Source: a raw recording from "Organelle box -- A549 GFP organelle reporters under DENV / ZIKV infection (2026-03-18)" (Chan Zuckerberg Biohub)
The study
Live A549 human lung adenocarcinoma cells, each well carrying one GFP-tagged organelle marker, were imaged in 3D every 6 h on a spinning-disk confocal, in two uninfected wells, one Dengue-virus well and one Zika-virus well per marker. The collection allows organelles to be compared across these conditions over time.

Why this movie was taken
It is one of 8 Zika fields with this marker, not chosen for what it shows, and may be uneventful. Left: GFP-tagged ATP1B3, a plasma membrane marker, as a maximum projection that may not span the cells' whole depth (gamma 0.7, fixed contrast; brightest parts can saturate). Right: label-free phase of the same field, one plane, reconstructed from brightfield. Scale 0.353 µm per pixel; fluorescence is reduced in size. Only 4 frames, at 0, 6, 12 and 18 h after the first; filming began a few hours after virus was added, exact delay and dose not given. No channel reports which cells are infected. Cells can move, divide or detach unseen between frames. Bleaching, drift and focus are uncorrected. Machine-predicted channels are not shown.

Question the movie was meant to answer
In a well given Zika virus, do the distribution and brightness of ATP1B3-GFP, or the cells' shape, number and attachment, change over 18 h, and if so how?

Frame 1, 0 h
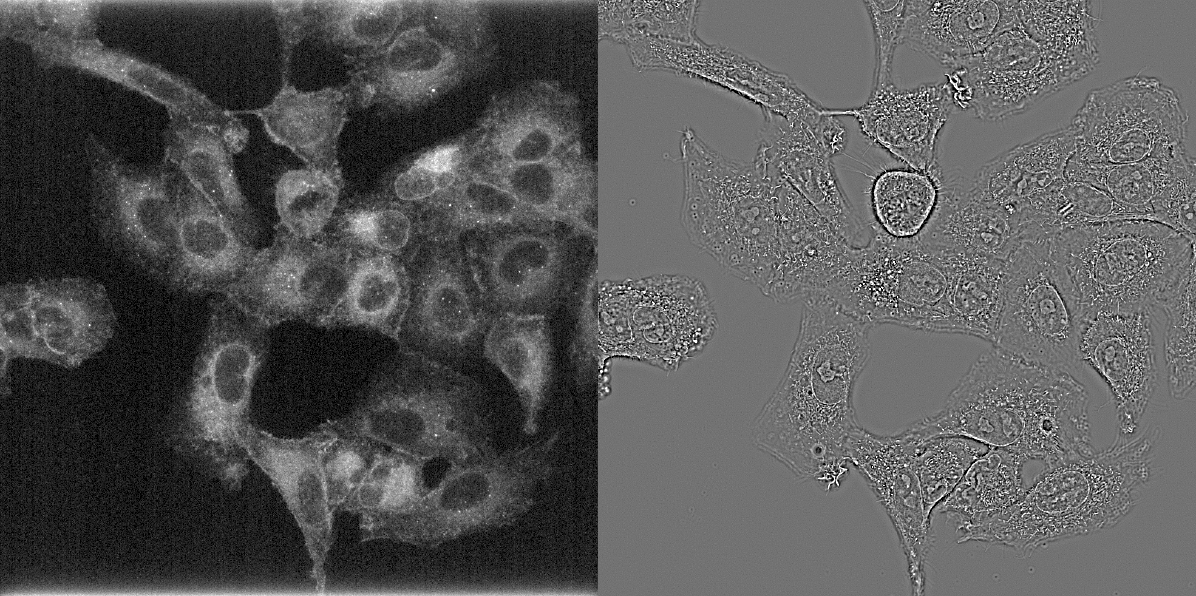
These A549 epithelial cells carry GFP on ATP1B3, the β3 subunit of the Na⁺/K⁺-ATPase. From other work, β subunits pair with the catalytic α subunit in the ER, help it fold, and accompany it through the Golgi to the plasma membrane, where the pump maintains the ion gradients that set volume and membrane potential. Zika virus replicates on remodelled ER membranes and buds into the ER, so infection could disturb the marker's synthesis and delivery as well as the cell surface itself. The movie asks whether it does, and whether cells round up or detach.

A few hours after virus addition, the cells are mostly flat and spread, joined in loose islands with open substrate between them. ATP1B3 outlines some cell contacts and edges, but much of it lies inside, around nuclei and along nuclear rims, as expected for protein in the ER, with scattered puncta that are probably transport or endocytic vesicles. A few cells hold dense patches beside the nucleus, perhaps Golgi or crowded ER; without an infection marker, these cannot be attributed to Zika. One rounded cell, still tethered by fine retraction fibres, excludes GFP from a central bar, probably its metaphase chromosomes, so its rounding looks mitotic rather than cytopathic.

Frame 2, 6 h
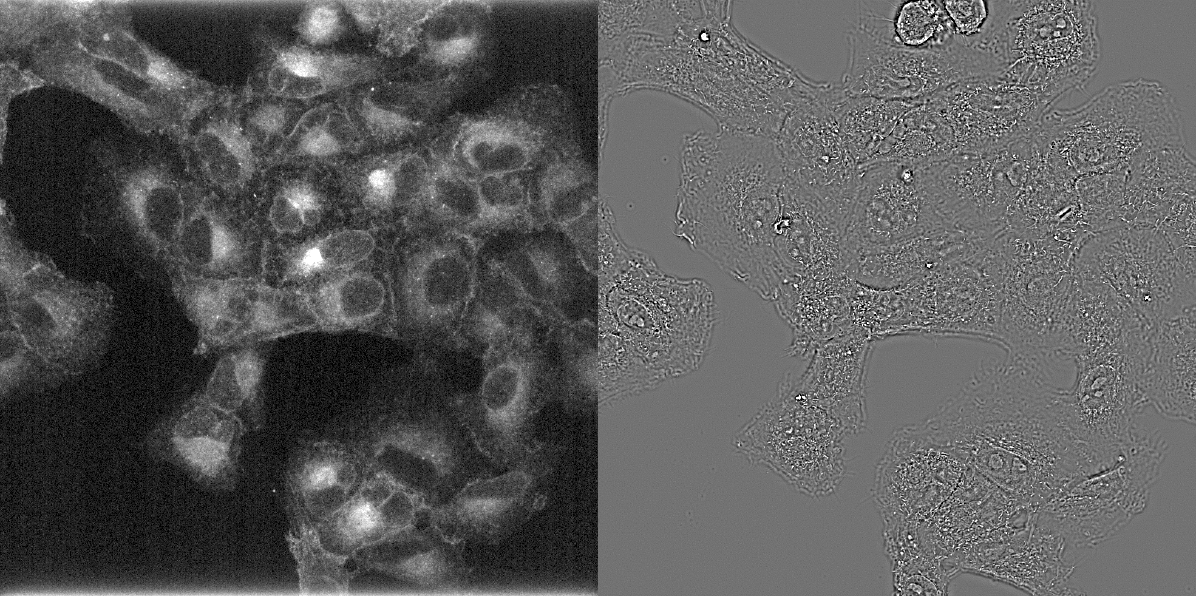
ATP1B3 is gathering beside the nucleus in many more cells. At 0 h only a few held dense patches; now compact juxtanuclear masses are widespread, and the brightest fade outward into surrounding cytoplasm. Several nuclei are flattened or indented against their mass, and in one the signal runs into a cleft between nuclear lobes. In other work, Zika draws ER membranes into a perinuclear replication zone, with the cytoskeleton rearranging around it and nuclei becoming kidney-shaped. ATP1B3 still in the ER would probably be swept into such a zone, so infection now looks the likelier cause, though stalled Golgi traffic could look similar and no infection marker settles it.

Thin lines of ATP1B3 persist at some contacts, so surface protein is not wholly lost. The cells remain spread, and the upper islands have joined as cells filled the gap. The earlier mitotic cell is no longer rounded, probably having divided and respread. Two new rounded cells lie side by side, perhaps daughters; nothing shows widespread detachment.

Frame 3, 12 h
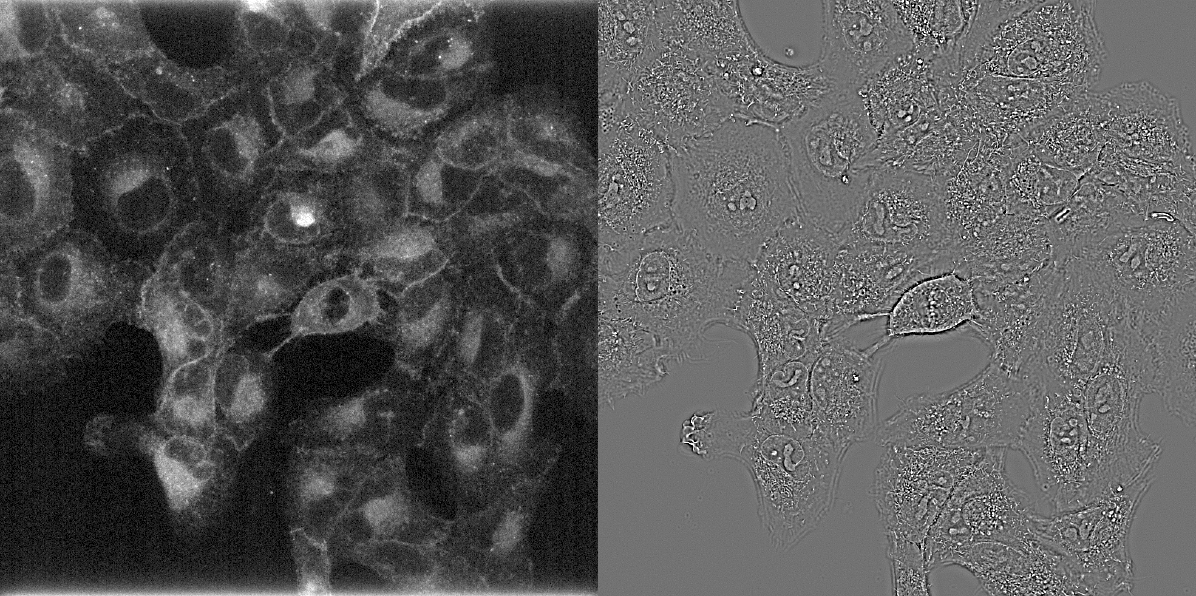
ATP1B3 is fading throughout the cells while it stays concentrated beside nuclei. Average signal over the cells has fallen by about a quarter since 6 h, but changed by less than a tenth in uninfected fields. The field total fell too, although more area is covered, so thinner spreading is not enough, and bleaching alone fits poorly with the steady uninfected cells. In other work, Zika represses host translation [PMC5225315]; less new ATP1B3 is a plausible cause, not one shown here.

Juxtanuclear masses are dimmer, yet they stand out from surrounding cytoplasm as strongly as at 6 h and still indent several nuclei. That fits the compact juxtanuclear ER compartment and bean-shaped nuclei known in Zika infection [PMC8699624], without proving it. Lines of ATP1B3 look longer where cells meet as the sheet closes, mainly because the interior has dimmed around them: surface protein is being kept more clearly than added.

One tethered cell at a gap edge has drawn up into a refractile lens. ATP1B3 fills its cytoplasm around a dark centre crossed by a line in phase, probably a metaphase plate. A crumpled lobe at the tip of a lower cell's thin extension is probably a ruffle or retracting tail. The earlier rounded pair is gone, respread or detached unseen. The sheet remains largely attached.

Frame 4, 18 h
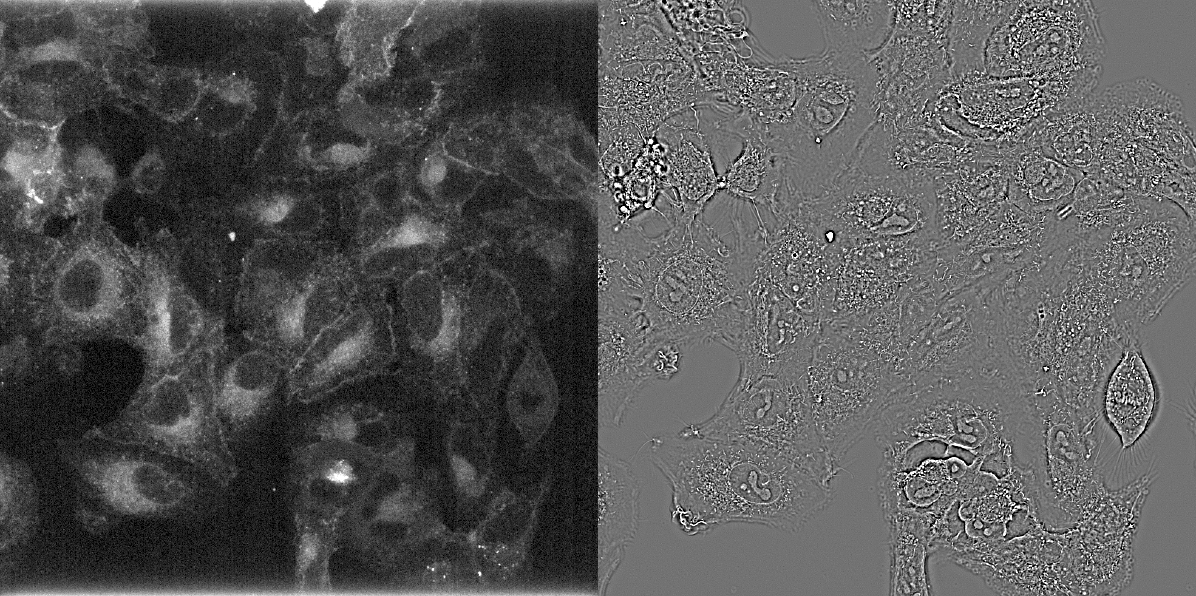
A localised cell collapse has appeared, while most of the sheet stays attached. At the left edge, cytoplasm has broken into crowded, refractile blebs, with intense patches of ATP1B3 where membrane is probably crumpled together. This looks like a dying cell, perhaps from Zika, though ordinary death is possible. Beside it, where a broad flat cell lay at 12 h, open space surrounds two small cells joined at a refractile point, either finishing division or retracting. In the lower island, cells have sharp, scalloped edges with clear spaces between them, either contacts pulling apart or large vacuoles.

Elsewhere cells still spread and divide. The lens-shaped cell at 12 h is gone and its gap filled, consistent with division and respreading. A new spindle-shaped cell on the right has a central bar, probably a metaphase plate. The lower-left cell is well spread and still carries a crumpled lobe at its edge, more likely a ruffle or retracting tail than a dying fragment.

ATP1B3 has faded further, to about 70% of its 0 h average over the cells, against 87-101% in uninfected fields. What remains is concentrated: masses and crescents beside nuclei contrast more with their surroundings than at any earlier time, the brightest now in a lower-island cell, while contact lines are patchier. Loss of protein with retention near the nucleus fits infection better than normal growth, though these are few fields and no marker identifies infected cells.

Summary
ATP1B3, the Na⁺/K⁺-ATPase β3 subunit, assembles with the α subunit in the ER, then travels through the Golgi to the plasma membrane [PMC8192048]. Zika replicates on ER membranes, so infection could disturb this route. At 0 h, spread A549 cells carried ATP1B3 mainly around nuclei and in puncta, with some at edges and contacts; only a few held dense juxtanuclear patches. By 6 h compact masses were widespread, several indenting nuclei. From then the signal faded across the cells, to about 75% of the 0 h average at 12 h and 70% at 18 h, but the masses stayed just as distinct from surrounding cytoplasm at 12 h and more so at 18 h. Contact lines looked clearer at 12 h, largely because the interior had dimmed, then patchier. By 18 h one cell at the left edge had collapsed into refractile blebs with intense ATP1B3 patches. Probable metaphase cells at 0, 12 and 18 h, and the growing sheet, suggest proliferation continued. The masses could be Zika-reorganised ER, Golgi cargo or both; surface protein persisted, so there was no complete trafficking block.

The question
Largely answered for what changed, less so for why. ATP1B3 concentrated beside nuclei between 0 and 6 h and stayed there, while average brightness fell after 6 h. A second field of the same Zika well did both. Four fields from two uninfected wells kept 87-101% of their brightness and showed far fewer strong concentrations from 6 h on, although they too have perinuclear crescents. Spreading alone cannot explain the fading, since the field total fell as covered area grew, and bleaching alone fits poorly with the steady controls. Covered area rose from about 60% to 78%; movement across the edges prevents an exact count of cell gain. Most cells stayed attached, with localised collapse at 18 h; in other work, infected A549 layers begin to lose impedance at around 24 h after infection [PMC9431523]. The contrast with uninfected wells supports a Zika effect, but one Zika well and no infection marker leave well-to-well differences possible.

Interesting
First, nuclei curve around ATP1B3 masses, especially at 6 and 12 h. In other work, Zika gathers ER into a compartment beside a bean-shaped nucleus, in a minority of infected cells at 12 h and most by 24 h [PMC8699624]. The match in shape is good, the identity of the masses unproven. Staining Zika NS3 or dsRNA, a Golgi marker, vimentin and lamin in infected and uninfected cells would test it.

Second, ATP1B3 dims while its masses persist. Flaviviruses including Zika repress host translation [PMC5225315], so new synthesis may fall while protein already made stays held in the ER; faster degradation would look similar. Confidence is moderate. A pulse-labelled tag on ATP1B3, with surface biotinylation in infected and uninfected cells, would separate synthesis, degradation and delivery.

Third, at 18 h the lower island shows newly sharp, scalloped outlines around several cells. These could be contacts pulling apart or large vacuoles, which Zika induces in other cells [PMC6971992]. Confidence is low from one phase plane. Z-stacks with E-cadherin, an ER marker and viral antigen would distinguish them.

